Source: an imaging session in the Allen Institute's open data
# One picture, different cells: how an eye movement rewrites mouse V1 far more than the areas above it

A mouse is paid in water to report when a picture changes. But its own eye keeps moving, about ten times a minute, and each jump puts the unchanged picture on a different patch of retina. In the session described here, one such jump, or saccade, was enough to replace most of the cells responding to a picture in the imaged part of primary visual cortex (V1). To those cells, a saccade looked much like a new picture. Three higher visual areas, recorded at the same time, kept much more of their responses, and most saccades drew no false report from the mouse.

Then, 37 minutes in, the mouse quit. The pictures went on, and the same circuit showed a second way of operating. Responses shrank, a rhythm of three to four beats a second appeared, and one almost silent neuron began to burst in time with it.

## The circuit and the task

V1 receives the retinal image through the thalamus and passes it to a ring of higher areas. Among them, the lateromedial area (LM) is nearest to V1 in the hierarchy, and the anterolateral (AL) and anteromedial (AM) areas lie further up. A cell's receptive field, the part of the scene it responds to, grows along the way. In anaesthetised mice its diameter is about 9 degrees in V1, 12 in LM and 22 in AM (D'Souza and colleagues, 2022). Saccades in head-fixed mice average about 11 degrees (Miura and Scanziani, 2022). A saccade is therefore probably comparable in size to a V1 receptive field.

This session followed 573 excitatory neurons in one four-month-old female mouse, head-fixed but free to run: 328 in V1, 66 in LM, 107 in AL and 72 in AM. They lay 173 to 275 micrometres deep, in the upper cortical layers. The calcium indicator GCaMP6f reported their activity about 11 times a second, as a fractional rise in fluorescence (ΔF/F).

One of eight natural pictures flashed for a quarter of a second, every three quarters of a second, with grey in between. It repeated until it was swapped for another, and a prompt lick then earned water. Occasionally a flash was left out. The mouse had learned the task on other pictures and was seeing this set for only the second session. While it worked, it ran at an average of 24 cm/s and caught 121 of 146 changes, typically licking after 0.36 seconds.

As usual in these layers, responses were sparse. The pictures drove 47% of V1 cells, 33% in LM, 24% in AM and only 7% in AL. Of these 200 cells, 133 responded to a single picture. The V1 share falls to about a quarter if the glow from surrounding axons and dendrites, the neuropil, is fully removed. All measurements below come from this one session, unless credited to others.

## Keeping a picture while the eye moves

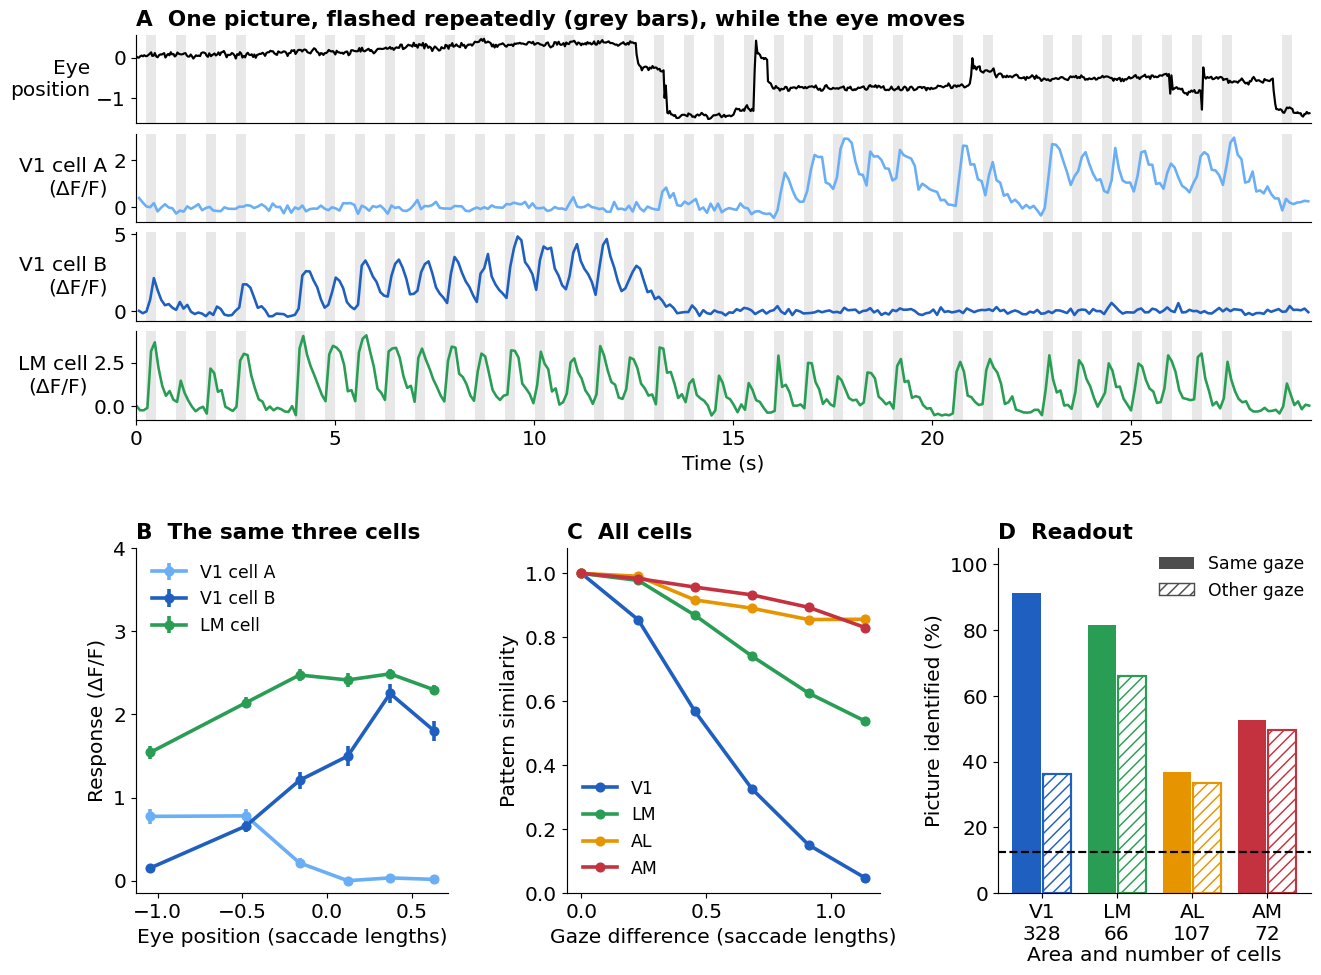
**1. A saccade hands the picture to different V1 cells.** The mouse made 377 horizontal saccades while working. Their size in degrees is not known, so distances here are given in lengths of the median saccade. Panel A shows a selected, clear example. One V1 cell answers flash after flash until the eye jumps, and then falls silent. Another, silent until then, takes over when the eye settles at a new position. Nothing on the screen has changed, and a cell in LM responds throughout.

This dependence on gaze was the rule in V1. It held for 114 of the 153 responsive cells. Among the 33 strongest responders, eye position predicted a third of the flash-to-flash variation in the response to their best picture. Running speed predicted 3%, and pupil size and brain movement predicted none.

The pattern of activity that marks a picture fell to half when gaze differed by half a saccade (panel C). It was more fragile in the deeper V1 cells, halving at 0.4 saccade lengths, than in the shallower ones, at 0.6. For gaze positions one saccade apart, the similarity of the V1 patterns was 0.11, on a scale where 1 means identical apart from noise. Time did far less: the first and second halves of the working period had a similarity of 0.94.

The cause is very probably the shift of the image on the retina. V1 activity revealed where the eye was pointing (correlation 0.75), but a rule learned from one picture was useless for the others (0.01). A general signal of eye position, or a movement artefact, should have carried over between pictures. Small receptive fields sliding on and off particular features would behave as these cells did. Much of what would pass for unreliability in these neurons was thus a faithful report of a different input.

**2. Higher areas hold on to the picture.** Across the same shift of gaze, pattern similarity was 0.62 in LM, 0.86 in AL and 0.83 in AM. LM was thus intermediate: about three quarters of its responsive cells also varied with gaze, though less steeply than the strong responders of V1. The AL and AM figures rest on only 8 and 17 responsive cells. Of 120 V1 cells that gave a sizeable response at either eye position, only 29 did so at both, and just 9 kept the same favourite picture. In the three higher areas together, the corresponding counts were 36, 25 and 18.

A downstream neuron would feel the difference (panel D). A weighted sum of V1 cells, tuned at one eye position, named the picture on 91% of fresh flashes at that position but on only 36% at the other. Chance is 12.5%. For the higher areas together, accuracy fell only from 89% to 80%. The contrast between areas survived when only running periods were compared. It also survived full removal of the neuropil.

V1 had not lost the information. A readout that had experienced all eye positions reached about 90%. What the higher areas offer is a description that carries over to a new gaze without relearning. The likely mechanism is pooling: a cell that sums inputs from many V1 positions keeps receiving drive when its feature moves. Each area was sampled in one small patch, however, so differences in which part of the picture each patch viewed may contribute.

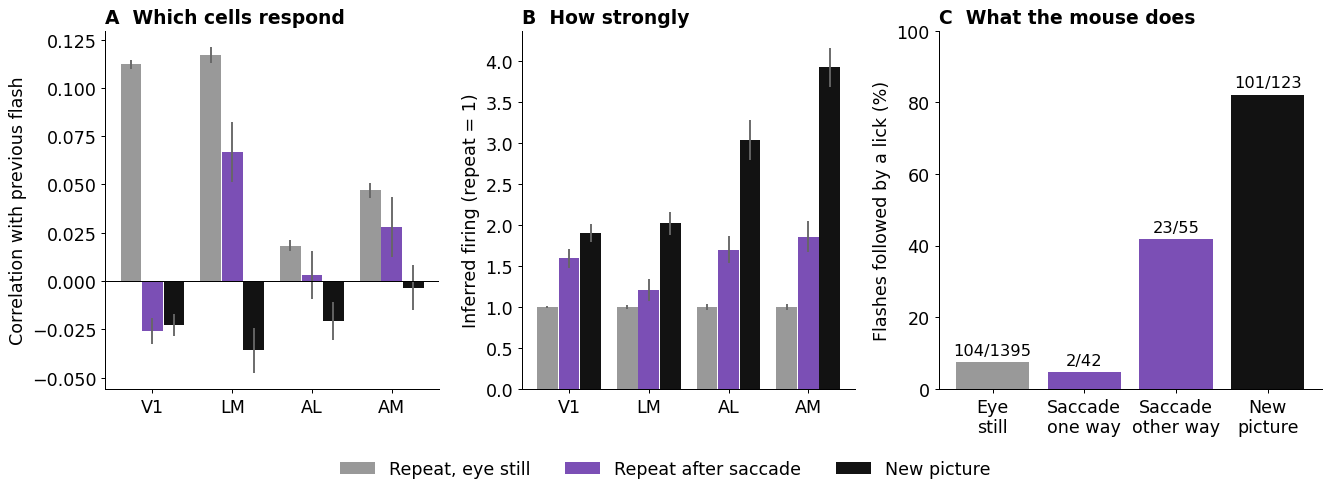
**3. Higher areas separate a new picture from a moved one better than V1 does.** Cortical cells respond less to a repeated picture and more to a fresh one. Modelling suggests that this adaptation could be the memory with which mice solve the task (Hu and colleagues, 2021). Saccades pose a problem for that scheme, because they too deliver the picture to rested cells.

V1 showed the problem plainly. With the eye still, its patterns on successive flashes were weakly but consistently correlated (0.11). After a large saccade the correlation was about −0.02, the same as after a real change of picture. V1's firing, inferred from the calcium signal, also grew, to 1.6 times its usual level after a saccade and 1.9 times after a change. The difference between those two values was not reliable, and much of V1's extra fluorescence was shared with the neuropil.

Higher up, the two events came apart (panel B). LM fired at 1.2 times its usual level after a saccade and 2.0 times after a change. AL gave 1.7 and 3.0, and AM gave 1.9 and 3.9. These responses were measured in the first 0.28 seconds, ahead of most licks. AL and AM did not ignore saccades: their firing more than doubled around the movement itself, while the screen was still grey. What set them apart from V1 was their much larger response to a change.

The mouse usually told the two events apart, but not always. It licked after 82% of changes, 26% of repeats that followed a large saccade, and 7% of repeats with the eye still. The saccade figure is 25 licks in 97 flashes, where the mouse's habits of timing predict about nine. The whole excess followed saccades in one direction, with 23 licks in 55 flashes against 2 in 42 for the other (panel C). Those saccades came while the mouse was already braking, as it does before licking. They may have fooled it, or they may have been part of getting ready to lick.

A plausible guess is that adaptation becomes a more trustworthy change detector once it acts on cells that tolerate a shift of the image. This session cannot show that the mouse relies on those cells. V1 is also known to receive a saccade signal from the pulvinar, a thalamic nucleus (Miura and Scanziani, 2022), which could help the brain discount its own movements. Nor is the large response in AM simply a decision to lick. Later, when the mouse sat still and ignored every change, AM's fluorescence still rose 2.8 times more for changes than for repeats, at about half the absolute size. In that state V1's proportional boost was about as large, so the ranking of areas applies to the working animal.

**4. Some cells answer after the picture has gone.** Among 155 cells with a reproducible time course, most rose while the picture was on. They reached half their peak after a median of 113 ms in shallow V1, 149 ms in deeper V1, 136 ms in LM and 104 ms in AM. This order does not follow the hierarchy. Calcium accumulates for as long as a cell fires, so it probably reflects brief versus sustained firing more than the arrival of input.

Seventeen of the 155 rose only after the picture had vanished, between 0.28 and 0.54 seconds from its onset. They occurred in all four areas. Apparent suppression was mostly the other face of such late firing. Eleven cells dimmed reliably during a particular picture, but ten of them peaked in the following gap, and only one fell clearly below its level on a blank screen. Rebound from inhibition, or a response to the contrast step back to grey, could explain them. Calcium imaging is poor at revealing inhibition in cells that are already quiet, so true suppression may be much commoner.

## After the mouse quits

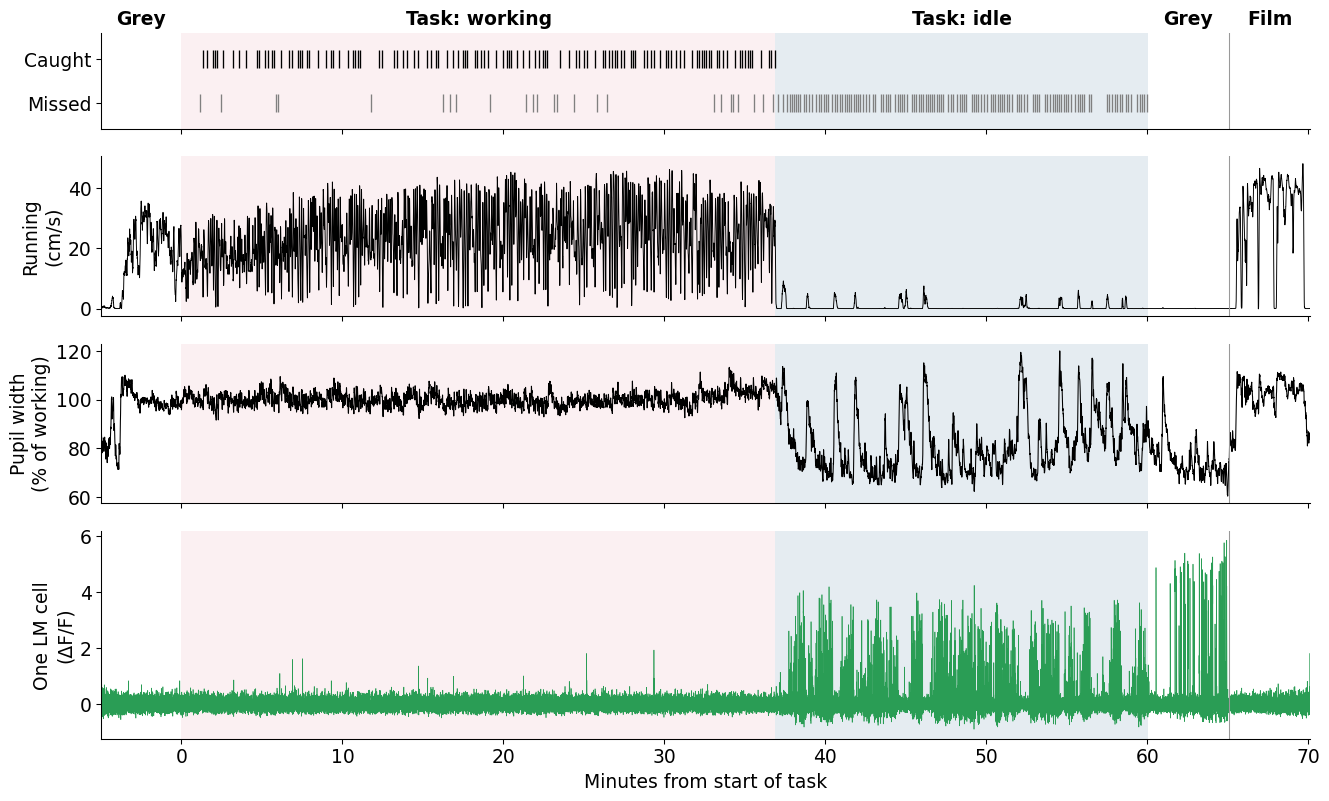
**5. Responses shrink, and return without the behaviour.** The mouse took its last reward 37 minutes into the task and stopped running at the same moment. It then missed all 131 remaining changes. For much of this idle period it sat still, its pupil about three quarters of its working width. Every minute or few, the pupil widened briefly, often with a little movement.

When the pupil was small, V1 cells gave 26% of the response they had given during running, for the same picture at the same eye position. LM kept 33%, AM 44% and AL 66%. Cells varied widely, and only the few in AL clearly fared better than V1. A readout of all the cells, which identified 95% of pictures during work, now identified 54%.

Fading of the recording cannot explain most of this, because the loss reversed. During the brief dilations, those V1 responses recovered to 70% and the readout to 77%. The average response over all V1 cells regained its working size. Yet the mouse answered none of the 22 changes that fell in these spells. A responsive visual cortex was not enough to make it work.

Motivation alone does not explain the loss either. While the mouse was still working, it stopped to drink each reward, and in those pauses V1 responses fell to 28% although the pupil stayed wide. Running and arousal are both known to amplify visual responses, and their withdrawal is the simplest explanation. Stopping and drinking cannot be separated here.

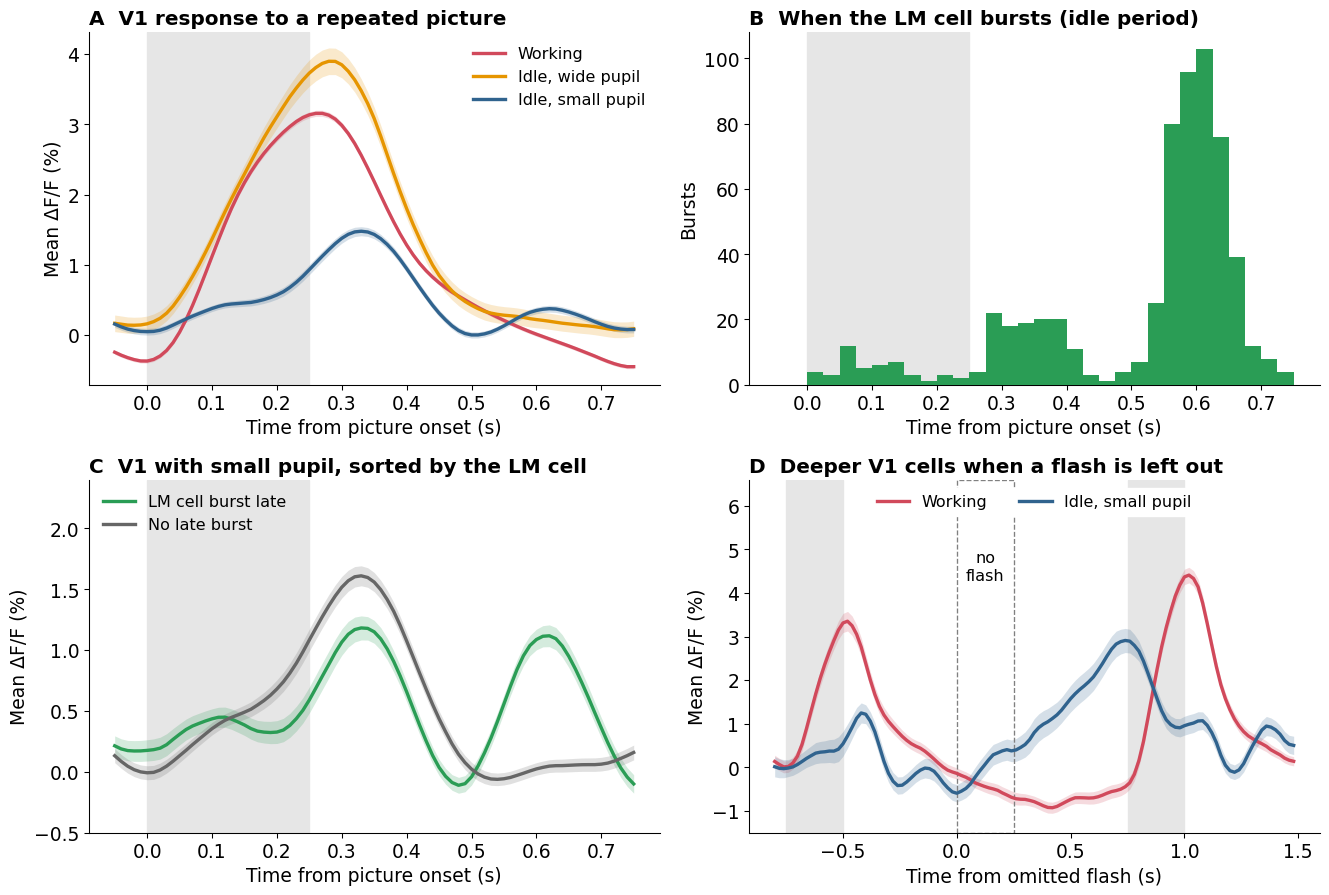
**6. The quiet cortex rings, and one LM neuron marks when it does.** In the working mouse, a flash produced a single wave in V1. In the quiet mouse with a small pupil, it produced up to three beats, at about 0.12, 0.33 and 0.62 seconds (panels A and C). The first two could be responses to the picture's appearance and disappearance. The third came when the screen had been blank for more than a third of a second. It was absent during work and all but vanished when the pupil widened.

One LM neuron followed this state with remarkable fidelity. It burst about once every two minutes during work and 27 times a minute during the idle period. Of its bursts after flashes, 72% fell on the third beat (panel B). It gave such a late burst after 31% of repeated flashes when the pupil was small, and after 3% when it was wide. All eight pictures could set it off. The flash set its timing: a late burst followed only 1 of 54 omitted flashes, but 35 of the 54 flashes that came next.

This one cell told what V1 was doing. When it burst late, V1's third beat measured 1.4% ΔF/F. When it did not, the beat was zero. The beat appeared on the same flashes in the rest of LM (1.2%), and more weakly in AM (0.6%) and AL (0.3%). The ringing was therefore an intermittent event shared across areas. In V1 it was diffuse, as strong in the neuropil as in cell bodies, so it may largely reflect incoming axons and dendrites. The LM cell's bursts were its own, far larger than any change around it.

When the flashes ended, the cell went on bursting on the grey screen, 21 times a minute, often in short trains with bursts about 0.28 seconds apart. The V1 neuropil rang with it. The rhythm thus does not need the flashes. During the closing film, through most of which the mouse ran, the cell fell almost silent again.

This resembles the 3 to 5 Hz oscillation known from electrical recordings in mouse visual cortex. That rhythm reduces visual responsiveness (Einstein and colleagues, 2017) and has been tied to the loop between thalamus and cortex (Nestvogel and McCormick, 2022). A reasonable guess is that each flash kicks a thalamus that has become prone to rebound bursts, and that this LM cell is unusually well coupled to the result. It was exceptional among the 573, and one neuron does not establish a cell type.

**7. A missing flash stirs V1 in the quiet state.** If V1 signalled a broken expectation, omissions should matter most while the animal attends to the sequence. The opposite happened (panel D). Across 100 omissions during work, the deeper V1 cells drifted down by less than 1% ΔF/F, and only 2 of 219 rose reliably. Across 54 omissions with a small pupil, their average signal climbed by 2.5%. The climb reached about twice the level that a real picture produced in that state, and overshot the level on a steady grey screen. It ended when the next picture arrived. Shallower V1 climbed about half as much. In 15 omissions when the idle mouse's pupil was wide, the deeper signal barely moved (0.3%).

Like the third beat, this rise was diffuse. No V1 cell rose reliably once the neuropil was fully removed, so it describes the surrounding axons and dendrites better than it does individual cells. Inhibitory VIP cells are known to ramp up during omissions among familiar pictures (Garrett and colleagues, 2020), and they could release excitatory cells from inhibition. A simpler guess needs no prediction at all. In the quiet state, each flash may impose a period of inhibition, and a skipped flash lets ongoing activity rebound.

## What this suggests about the system

These V1 cells did not have a fixed answer to a picture. Where the eye pointed decided which of them responded, and the animal's state decided how strongly and with what rhythm. The higher areas also weakened in the quiet state, but they were much steadier against shifts of gaze, and they reacted most when the picture itself changed. The steadiest, AL and AM, had the smallest share of responsive cells and named the picture least accurately from a fixed viewpoint. Whether the mouse's choices depend on that steadiness would take an experiment that moves the picture deliberately and silences those areas.

